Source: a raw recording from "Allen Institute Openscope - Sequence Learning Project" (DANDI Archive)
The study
Head-fixed mice on a running wheel passively watch three 2 s greyscale natural movie clips (A, B, C) while two-photon microscopy images four visual cortical areas at two depths each. Random-order sessions come before and after training on a fixed A-B-C sequence. The study asks whether neurons come to predict a learned sequence, and whether this is common to several areas.

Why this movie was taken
It is one of many recordings, not chosen for its content: a random-order session with 5 earlier training sessions on record, 10 min in. Awake female mouse 703102 (148 days, Cux2-CreERT2;Camk2a-tTA;Ai93), lateromedial visual cortex (LM), 159 µm deep. GCaMP6f in upper-layer excitatory neurons brightens when a cell fires. Left: fluorescence, fixed contrast. Right: same field as dF/F against each pixel's median in this clip, 0% black to +71% white; flickering speckle is noise. Pixels 1.19 µm; 142 frames over 59.32 s, about 0.42 s apart, each averaging 4 raw frames, so fast timing is blurred. Motion-corrected, cropped, shrunk and smoothed. Stimuli change every 2 s, from 0.8 s: C, A, grey, B, A, B, B, A, C, A, C, grey, A, grey, A, B, grey, C, B, C, A, B, C, C, B, C, B, grey, B, grey (C at the start). Running speed 0 throughout.

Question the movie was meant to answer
Which cells change in brightness, when, and is there any relation to the clip or grey screen being shown?

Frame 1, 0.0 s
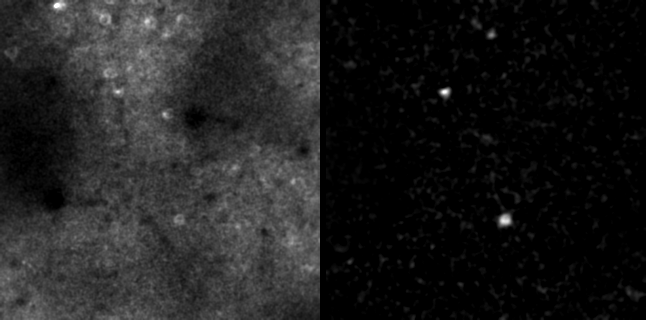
These are excitatory neurons of layer 2/3 in LM, a higher visual area that receives input from V1 and from other cortical and thalamic sources. When a neuron spikes, voltage-gated channels admit calcium, which binds GCaMP6f; the fluorescence rises quickly and decays over several hundred milliseconds, so it reports recent firing. Many somata appear as rings because the indicator is largely excluded from the nucleus, within a haze of labelled dendrites and axons. Blood vessels carry no indicator: the compact dark spots with side branches are probably penetrating vessels, and the broad dim regions probably lie in the shadow of surface vessels.

The random clip order tests what each cell prefers and whether earlier training on A-B-C left a trace, with the mouse stationary, so running cannot explain changes.

With clip C on screen, activity is sparse, as is typical of layer 2/3. Two somata, one in the upper part of the field and one below centre, are well above their own medians, and a third near the top is weaker. A faint strand leaving the lower cell may be its dendrite. The brightest soma, at the top edge, shows no comparable dF/F rise, so it probably has high resting fluorescence. Whether C drove these cells needs repeats.

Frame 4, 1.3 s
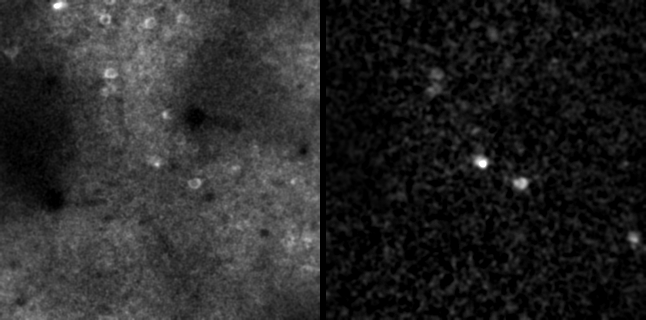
The small active set has turned over almost completely. Late in the first C, the upper cell has faded by 0.4 s and the one below centre dims, then is lost by 0.8 s, about as fast as GCaMP6f decays once spiking stops. A central neuron, barely raised at 0.0 s, brightens at 0.4 s, then also falls silent.

C restarts at 0.8 s, when no soma stands out. By 1.3 s two neurons near the centre are bright, one near the right edge is weaker, and two neighbouring somata in the upper left are fainter; none is a cell seen active at 0.0 s. These cells probably respond to C's opening images or its onset, and the earlier ones to its later images, although spontaneous firing is possible. If so, the first group should return near 2.0 s. The faint field-wide lift may be neuropil, the summed activity of dendrites and axons, but a global brightness shift could mimic it.

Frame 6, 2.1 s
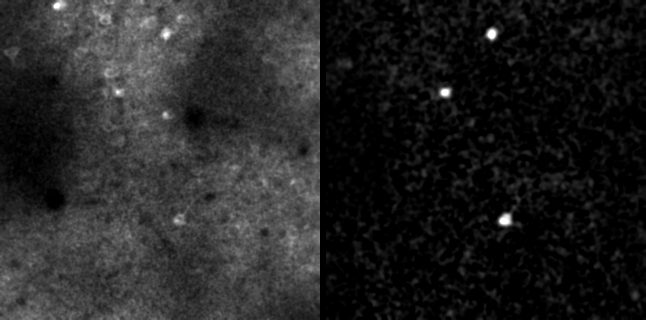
The same small group of neurons appears to be firing again at the same point in clip C, as predicted, which favours responses locked to particular images over spontaneous firing. The top neuron fires first, already bright at 1.7 s; the upper one is then only beginning to rise, and the one below centre joins by 2.1 s. Their positions match the cells active at 0.0 s, about 2 s (one clip length) earlier. The top cell was weaker then, perhaps because it was already decaying or because its response varies.

The lower cell again shows a thin process, in raw fluorescence too, supporting a dendrite filled with calcium by its own spikes. The upper cell lies beside the faint pair seen at 1.3 s and is a separate neuron.

The early-C neurons near the centre fade by 1.7 s and are lost by 2.1 s, so activity passes between cells as the images change. Two passes of C cannot show selectivity for C or any effect of training; A and B are needed. If the match holds, the central neuron should fire near 2.5 s.

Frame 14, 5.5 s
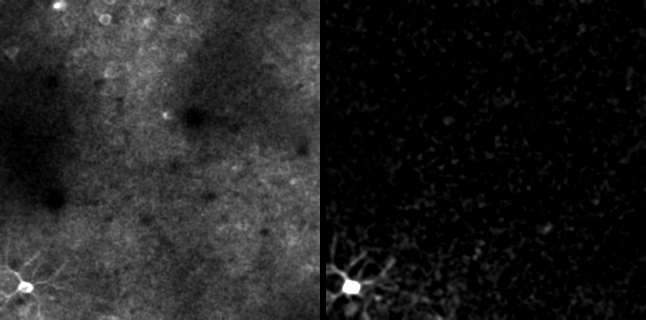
The switch from C to A recruits a different set of neurons, and the grey screen then leaves nearly the whole field quiet. At 2.5 s the below-centre cell is still bright, and the central cell expected then returns at nearly its earlier strength (29% above its median, against 36% at 0.4 s), so the match with the first C holds.

As A begins, a neuron in the upper right fires at 2.9 and 3.4 s. One right of centre follows at 3.4 and 3.8 s, with several weaker somata. By 4.2 s it has faded, while a lower-left neuron and another just below the upper C cell fire strongly. Different images in A probably drive these in turn, but this is A's first pass.

Grey begins at 4.8 s. A second lower-left neuron, distinct from the late-A cell, is faint at 5.0 s and very bright by 5.5 s, with dendrites radiating from its soma. It probably fired a burst whose back-propagating spikes opened dendritic calcium channels. This could be an offset response to A or spontaneous; later grey periods can separate them. The surrounding quiet suggests that most earlier activity was visually driven.

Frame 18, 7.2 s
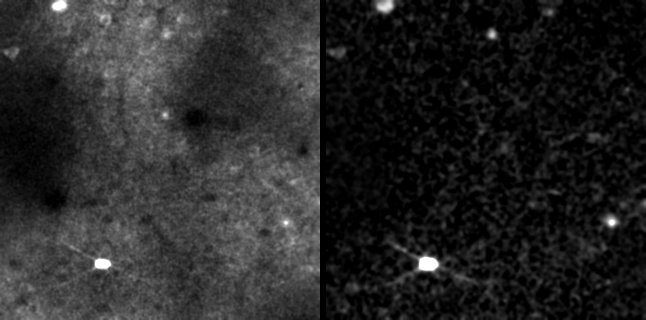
Grey does not silence LM, and the arrival of B then recruits another sparse set. The lower-left neuron's burst has ended: its dendrites fade first and are lost by 6.3 s while its soma lingers to 6.7 s, probably because thin processes have more membrane per volume and clear calcium faster, though their signal also nears the noise sooner. The top neuron that fires late in C rises at 5.9 s and stays at or near its peak from 6.3 to 6.7 s, over a second into unchanging grey and as strongly as it did in C. A C-responsive cell therefore also fires without C, probably from spontaneous or internally generated input, which weakens the earlier inference that most activity is visually driven.

B starts at 6.8 s. By 7.2 s another lower-left neuron fires strongly, its dendrites visible, and a small one near the right edge joins. The first was already faint at 6.7 s, too close to onset, given frame averaging, to call a B response. The top-edge soma, previously steady, rises from 6.7 s, so it is active too. The faint field-wide lift resembles that after C began, consistent with onset-driven neuropil.

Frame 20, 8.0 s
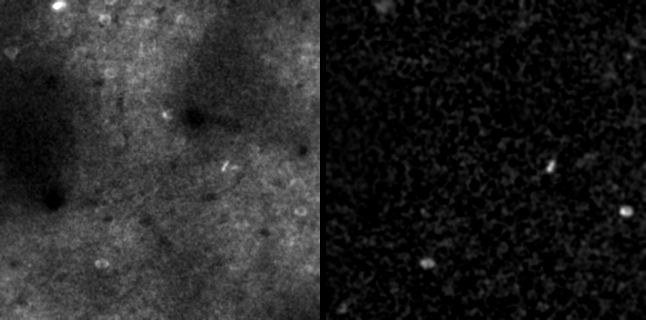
The early-B group is shutting down about 1.2 s into the clip while a few other cells take over, the same passing-on of activity seen within C. The lower-left neuron has stopped its strong firing: its dendrites are lost by 7.6 s while the soma stays bright, then fades to a faint ring by 8.0 s as the calcium clears. This repeats the dendrite-first decay of the earlier bursting cell. The small right-edge source and the top neuron have nearly gone by 7.6 s and are lost by 8.0 s, and the top-edge soma sinks toward its median.

A bottom-left corner cell, just below the neuron that burst in grey, is briefly active at 7.6 s, and winding processes at lower right light up faintly. A ring-shaped soma near the right edge, beside but separate from the small source, rises faintly then and is clear by 8.0 s. Right of centre, a short, branched streak appears with no soma ring, probably a dendrite of a neuron whose body lies outside this plane. If B's images drive these cells, the lower-left neuron should return near 11.2 s and the later ones near 12.0 s.

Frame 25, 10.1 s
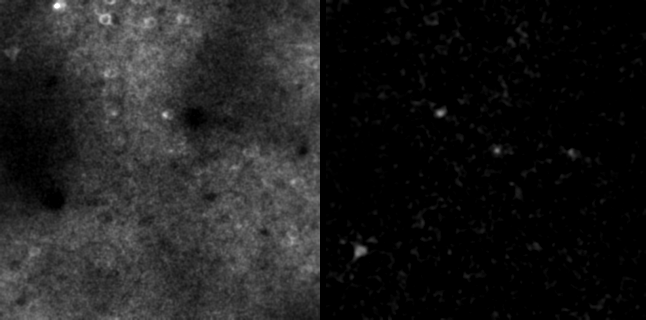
The second showing of A gives the first evidence for repeatable A responses. By 10.1 s, about 1.3 s into the clip, a lower-left neuron and one in the upper left of centre rise together, the pair that fired at 4.2 s, at nearly the same point in A. They reach only about a third of their earlier brightness. The early-A neuron right of centre does not clearly return, so reliability probably differs between cells.

Late B ends with the right-edge ring cell peaking at 8.4 s and fading by 8.8 s, while a curved process left of centre, without a clear soma, lights up at 8.4 s. A soma low and right of centre then becomes very bright at 8.8 s and decays to near nothing by 10.1 s; a small central source beside the dark vessel rises with it. This falls on the B-to-A switch, so late B, A onset and spontaneous firing all fit; the B-to-B boundary at 12.8 s can help separate them.

The neuropil sinks during A, with the field almost silent at 9.7 s, so a new clip does not always lift it.

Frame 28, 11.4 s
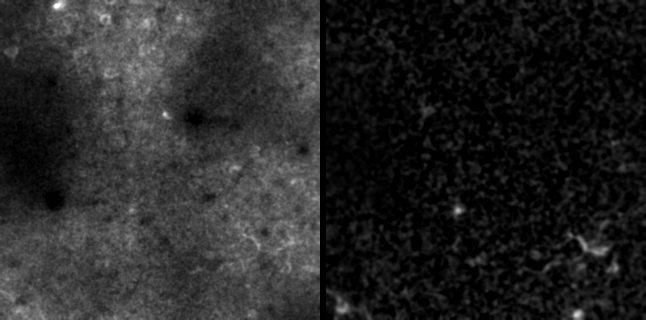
The second showing of B begins by replacing A's small active group with another, and lifts the whole field again. The late-A pair is nearly gone by 10.5 s, so its response on this pass was simply weaker, probably with fewer spikes.

B starts at 10.8 s, with just one faint upper-left soma at 10.9 s. By 11.4 s neurons near the centre, at the bottom edge and in the bottom-left corner are active. The corner cell matches the one seen at a similar phase of the first B, but the strong lower-left burst predicted near 11.2 s does not recur, weakening the case that B drove it.

At lower right, winding branches light up together without an obvious soma, more strongly than at 7.6 s, 0.8 s into the first B. They are probably dendrites of one neuron lying out of plane, filled with calcium by back-propagating spikes, although strong local input could also do this. The diffuse lift repeats that at B's first onset, favouring visually driven neuropil.

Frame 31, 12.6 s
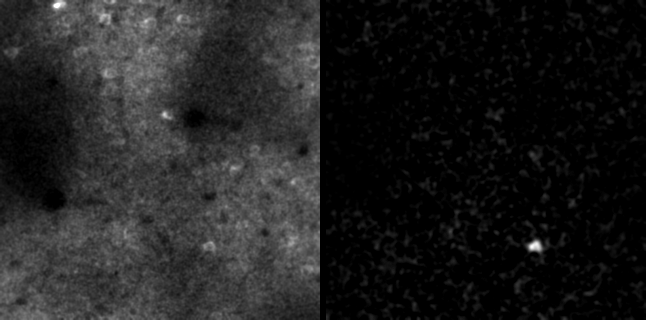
Late in the second B, the early-B group falls silent and one neuron low and right of centre fires strongly, now the best evidence here for a B response. By 11.8 s the winding dendrites have lost nearly all their signal and the central soma is gone, while the bottom-left corner cell lingers until 12.2 s, in line with faster calcium clearance in thin processes.

The new burst appears within one frame at 12.6 s, about 1.8 s into B, as a filled-in soma in otherwise quiet tissue. It is apparently the cell that flared at 8.8 s, at nearly the same point in B. A-onset drive becomes unlikely, because B comes next; late-B images fit best, though two passes cannot exclude chance.

The predicted right-edge cell shows at most a faint spot at 12.2 s, so its recurrence is unconfirmed. The neuropil sinks again, suggesting that its lift at B onset is transient.

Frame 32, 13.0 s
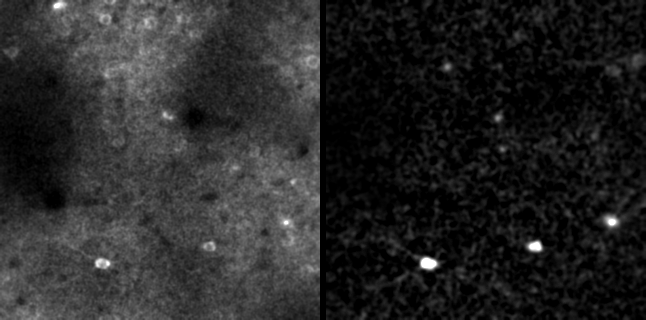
The restart of B coincides with a strong new burst, while the late-B neuron low and right of centre carries its firing across the boundary. That neuron brightens further from 12.6 to 13.0 s; because it began before the restart at 12.8 s, late-B images remain its likeliest drive, with continued spikes or calcium build-up.

In the same frame a lower-left neuron goes from undetectable to very bright, a ring soma with a thin dendrite leading away, so its spikes have probably carried calcium into the branch. A compact source near the right edge joins it, also trailing a faint process. This pairing resembles the early-B group at 7.2 s. If they are the same cells, B onset may drive them unreliably, since the lower-left burst was missing near 11.2 s; frame averaging leaves a start just before onset possible.

Weaker somata near the centre and in the upper left also rise, and the neuropil lifts slightly, as at both earlier B onsets.

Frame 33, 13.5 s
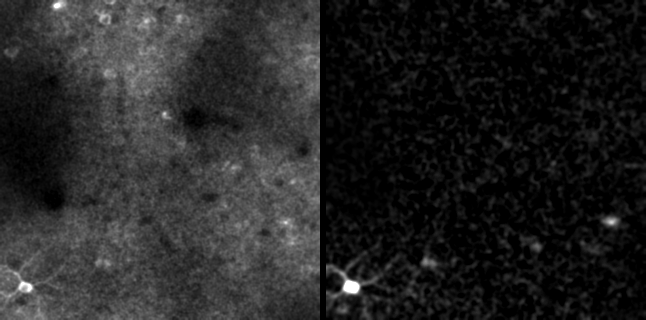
A neuron near the bottom-left corner now fires a strong burst about 0.7 s into B, just as the B-onset cells shut down. It was undetectable at 13.0 s. Its soma is now very bright, and several branching processes are visible in raw fluorescence too, probably basal dendrites lying in this plane and filled with calcium by back-propagating spikes. Its soma and branches match the cell that burst in grey at 5.5 s, and it did not burst in either earlier B, so B images alone do not explain it.

The true corner cell, seen at 7.6 and 11.4 s, is a separate soma just below and is only weakly raised here. It has now been active at nearly the same phase of all three B showings, rivalling the late-B neuron as evidence for a B response.

The other lower-left neuron falls from very bright to a faint soma and loses its dendrite, so its burst was brief. The late-B neuron is also nearly gone, while the right-edge source lingers. The weaker onset cells have faded and the neuropil lift is subsiding, again suggesting a transient onset response.

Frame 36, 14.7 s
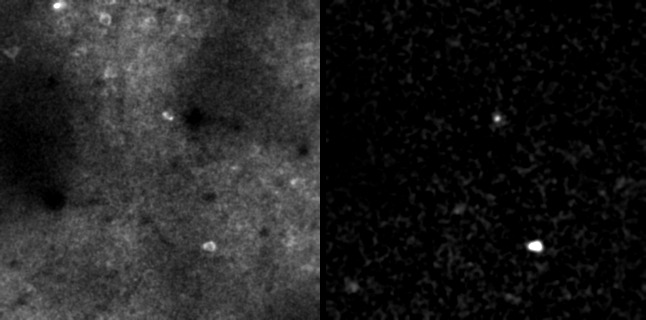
The neuron low and right of centre fires for a third time at the end of B, making it the strongest case yet for a response locked to particular images. It is silent at 14.3 s, then its ring-shaped soma is very bright at 14.7 s, about 1.9 s into the clip, matching its bursts near 8.8 and 12.6 s. Those B showings were followed by A, B and now A, so the late part of B, rather than the next clip, is the likeliest drive. Chance is much less plausible, but a signal anticipating the clip's end remains possible. The next test comes near 32.6 s.

The lower-left neuron that burst at 13.5 s has meanwhile stopped: its dendrites have mostly faded by 13.9 s while the soma stays bright, then the soma dims to a trace by 14.7 s, the same dendrite-first clearance it showed in grey. A small central source beside the dark vessel also brightens at 14.7 s, more weakly, as it did with the late-B neuron at 8.8 and 13.0 s. The surrounding neuropil stays low, as in earlier late-B periods.

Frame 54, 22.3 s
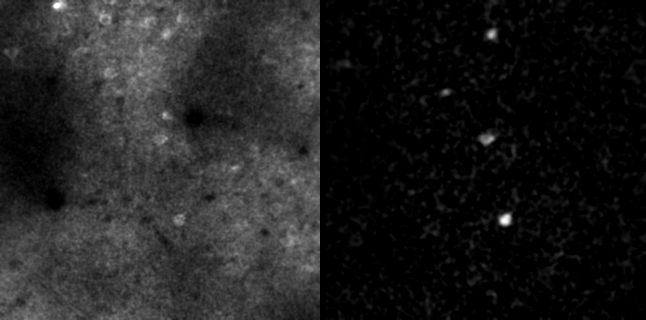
Two rounds of A then C draw back much the same neurons at matching points in each clip, strengthening the case that particular images drive them. In A, the early-A neuron right of centre returns at 15.6 and 19.4 s, about 0.7 s in. The lower-left neuron and the one just below the upper C cell fire together at 16.0 to 16.4 s and again at 20.2 s, their third and fourth showings in four passes. A top neuron, barely raised at 16.0 s, is clear at 19.8 s, just ahead of that pair.

In C, one central neuron is active at both 17.2 and 21.0 s, within 0.4 s of onset, with a neuropil lift that is stronger on the second pass. The top cell follows at 17.7 and 21.9 s, the upper cell peaks at 18.1 and 21.9 s, the below-centre cell at 18.1 and 22.3 s, and a second central neuron at 18.5 and 22.3 s. The whole C group thus takes turns twice in nearly the same order, with variable strength. C follows A here but followed C at 0.8 s, so these cells need neither B beforehand nor the trained order.

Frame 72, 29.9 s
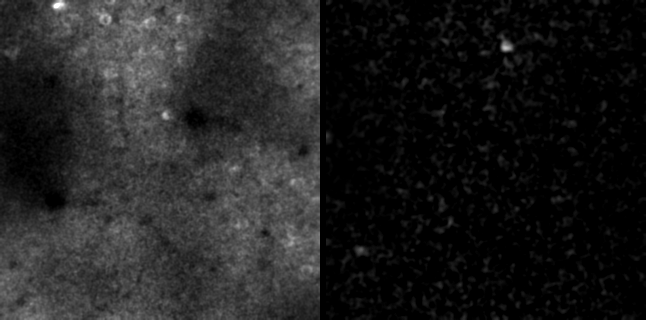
A's late group returns for a fifth pass, even after grey, so these neurons need no particular clip beforehand. At 25.2 s an upper-right A-onset neuron fires, at 25.7 s the early-A neuron right of centre, and at 26.1 s, 1.3 s in, the lower-left neuron with a dendrite visible and, brighter still, the one just below the upper C cell. A top neuron, separate from the late-C top cell, joins them. The next A, also after grey, repeats the order: onset cell at 29.0 s, early-A cell at 29.4 s, and by 29.9 s, 1.1 s in, the top neuron is clear, the lower-left one faint and its partner undetectable. The top cell probably responds to slightly earlier images than the pair.

Grey is quiet but not silent. A weak central-left soma and patchy neuropil persist at 23.6 s. From 24.0 s, still 0.8 s before A, the top-edge soma bursts, with dendrites filled, and stays raised into A, so A did not start it. At 27.8 s several somata along the top edge fire together, 1.0 s into grey. The lower-left cell that burst in grey at 5.5 s stays silent after A's offset at 26.8 s, so that burst was probably spontaneous.

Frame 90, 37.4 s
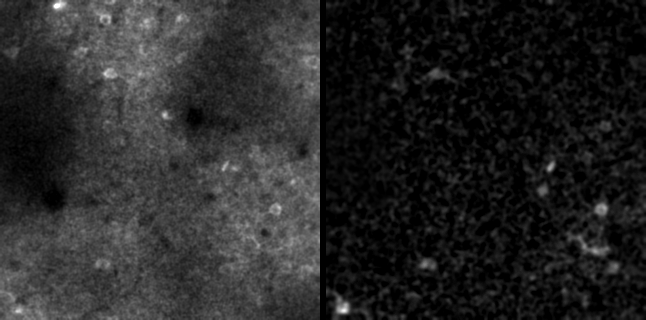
B recruits its sequence twice more. At 31.1 s, 0.3 s after A gives way to B, the lower-left B-onset cell seen at 7.2 and 13.0 s fires strongly; the bottom-left corner neuron follows at 31.6 s, and the late-B neuron is very bright at 32.8 s, as predicted, now just before grey. In the next B, which followed C, the onset cell fires at 37.0 s, so its absence near 11.2 s now looks like unreliable firing. By 37.4 s, 0.6 s in, the corner neuron and the winding lower-right dendrites return, matching 11.4 s. This phase match makes B-driven firing of the dendrites' hidden neuron likely. A ring-shaped soma above the dendrites, a short streak right of centre and several weaker sources join, with another neuropil lift.

Before these, A's late pair fires at 30.3 s. Grey is nearly silent at 33.7 s. In the C that follows it, the early central neuron fires at 35.3 s, the top and upper cells at 35.8 s and the below-centre cell at 36.2 s, so C's order survives a grey lead-in. Again, no trained order is required for these responses.

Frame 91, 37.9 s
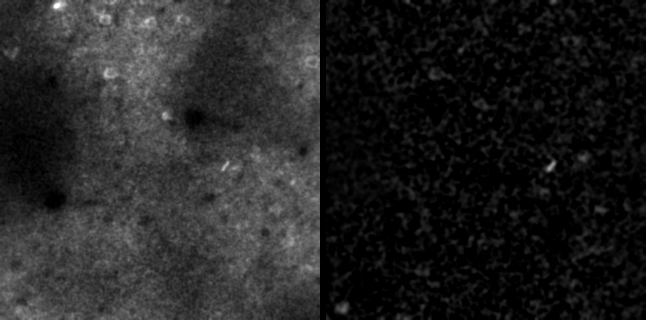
The early-B neurons shut down together about 1.1 s into the clip, and their activity falls almost as fast as GCaMP6f can report. The winding dendrites are reduced to a faint trace, the ring-shaped soma above them is barely visible, and the lower-left neuron is lost in the noise. The ring-shaped soma fades with the branches but was not active with them at 7.6 or 11.4 s, so it is probably a different neuron that fired only a few spikes. The bottom-left corner neuron keeps a dim soma, as expected after a stronger burst, and the neuropil lift is subsiding.

One short process right of centre stays about as bright as at 37.4 s, in raw fluorescence too, so it is probably still receiving calcium. It has no soma ring and matches the streak seen at 8.0 s, 1.2 s into B, so it may be the same dendrite of an out-of-plane neuron, driven by mid-B images. A neighbouring source rises only weakly. The late-B neuron is silent, as its phase predicts; its test comes near 38.7 s.

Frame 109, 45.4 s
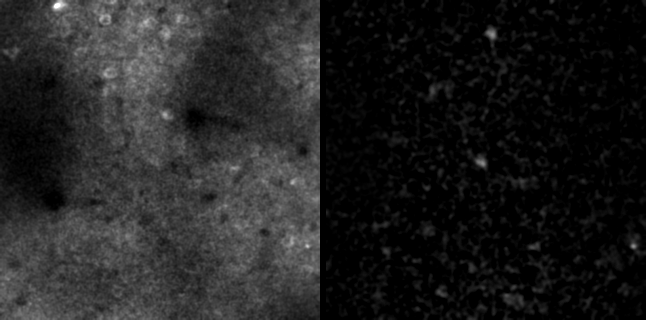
The late-B neuron fires again, and C, A and B then draw back familiar cells in turn. That neuron, low and right of centre, is already bright at 38.7 s, before C begins at 38.8 s, so it marks B's end, now before a fourth kind of transition. In C the top and upper cells fire at 40.0 s and the below-centre cell is very bright at 40.4 s, though the early central neuron is weak. In A the early neuron right of centre is strong at 41.7 s, and by 42.1 s the late pair fires, the lower-left cell with dendrites filled.

The lower-left soma at 42.9 s is the B-onset cell, brighter still at 43.3 s; the corner neuron follows at 43.3 to 43.8 s. The field is almost silent at 44.2 s, 1.4 s into B, before the late-B neuron rises at 44.6 s and peaks at 45.0 s, just into C.

By chance, A, B and C now run in trained order. At 45.4 s the early-C central neuron joins the top cell, a right-edge source and a faint upper-left pair, much as at 1.3 s. The B-onset, corner and late-B responses stay within the range of earlier passes, so the trained order brings no obvious extra response.

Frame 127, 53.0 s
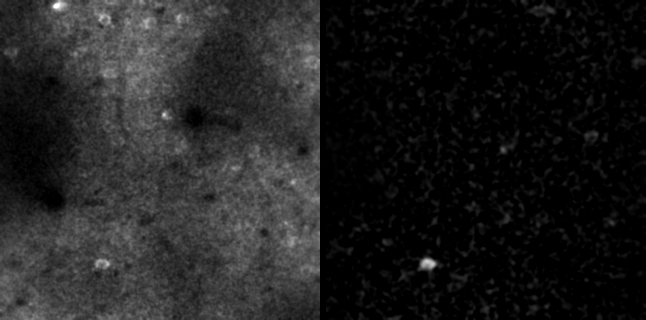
Three C passes show the C neurons taking turns in the order seen at 1.7 to 2.1 s. In the C that completed the trained order, the top and upper cells peak at 45.9 s and the below-centre cell at 46.3 s, the last only weakly, so there is again no extra response. In the next, the top neuron is very bright at 48.0 s with a neighbouring soma and the upper cell, and the below-centre cell follows at 48.4 s. In the last, the early central neuron fires at 51.3 s, the top at 51.7 s, and the upper and below-centre cells peak at 52.2 s. This staggering fits different images driving each cell, whether C follows B or C.

B again recruits the lower-left onset neuron, moderately at 49.2 s and more strongly at 53.0 s, only 0.2 s in; frame averaging means it could have begun just before onset. The corner neuron follows at 49.6 s, and the late-B neuron is very bright at 50.9 s after a faint start at 50.5 s, when the curved process also lights up. The short streak right of centre brightens at 48.8 s as C gives way to B, so mid-B images cannot be its only drive. The neuropil is raised at 49.2 but not 53.0 s, so its lift may need more time.

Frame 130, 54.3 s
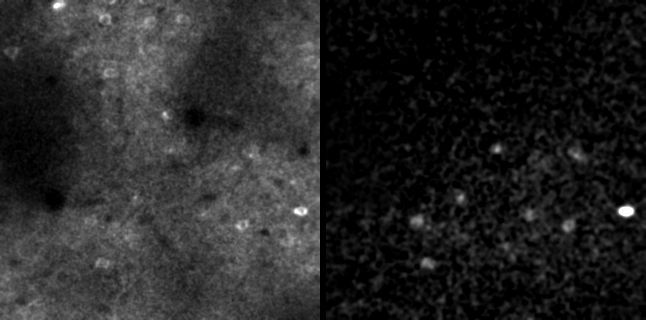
The early-B cells fall silent, then a broad mid-lower group fires together about 1.5 s into B. The lower-left onset neuron fades to a trace by 53.4 s, when the bottom-left corner cell flickers on weakly at its usual phase, and no soma stands out at 53.9 s. Within one frame a neuron near the right edge then becomes extremely bright, probably firing a strong burst. It is apparently the ring cell that peaked 1.6 s into B at 8.4 s and rose weakly in several later Bs, so B images could drive it, though with very variable strength.

About six weaker somata join, with a lift in neuropil about three times larger in the lower half than the upper. The lower-left onset neuron fires again, and a soma left of centre that had otherwise fired early in A joins too, so the group mixes cells with different clip timing. Earlier B showings were quieter at this point, so shared local input or an arousal change may add to the visual drive; sideways movement is negligible, though a small focus shift cannot be excluded. A ring low and right of centre lies apart from the late-B neuron, which is still silent. This weakens the idea that the neuropil lifts only at onset.

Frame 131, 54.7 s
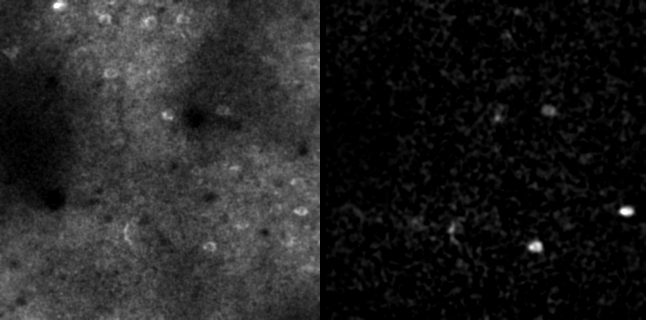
The late-B neuron, low and right of centre, fires again at its usual phase. It was undetectable at 54.3 s, and its ring-shaped soma is very bright by 54.7 s, about 1.9 s into B and just before grey. This matches the bursts near 12.6 and 14.7 s and again favours late-B images.

The right-edge neuron stays bright but is dimming, consistent with calcium clearing after its burst. The rest of the broad group has almost gone and the neuropil has dropped, so that episode was brief: probably a few spikes per cell from shared input. A small central source beside the dark vessel rises, as it did with the late-B neuron at 8.8, 14.7 and 50.9 s, so the two probably respond to the same part of B. Lower left of centre, a curved process lights up without a clear soma, probably the dendrite of an out-of-plane neuron; it was also active late in B at 8.4, 44.6 and 50.5 s, so it too probably responds to late-B images.

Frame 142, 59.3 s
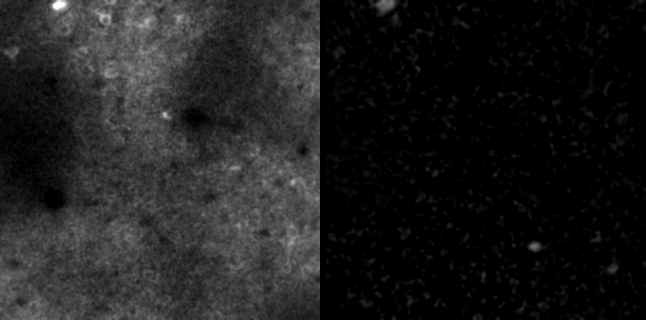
The last pass of B, starting from grey, draws back much of its sequence, and its late-B neuron is again strong. Grey first quieted the field, with the late-B and right-edge neurons lost by 55.5 s, but at 56.0 s three neurons fire together 1.2 s into grey: two near the right edge and the late-C top cell, which also fired in grey at 5.9 s. They fade by 56.4 s, probably spontaneous or internally driven firing.

At 57.2 s, 0.4 s into B, the lower-left onset cell fires moderately, with the small right-edge source. By 57.6 s the bottom-left corner neuron takes over and the neuropil lifts broadly. At 58.5 s, 1.7 s in, the late-B neuron and the right-edge neuron return faintly; the late-B cell is then very bright at 58.9 s, as B ends, and still visible at 59.3 s, 0.5 s into the final grey, as its calcium clears.

The top-edge soma flares at 56.8 s, within a frame of the grey-to-B switch, and rises again in grey at 59.3 s, so it follows no one clip.

Overall, several cells mark particular moments in a clip whatever preceded it, with variable strength. One minute of random order cannot show whether training shaped this.

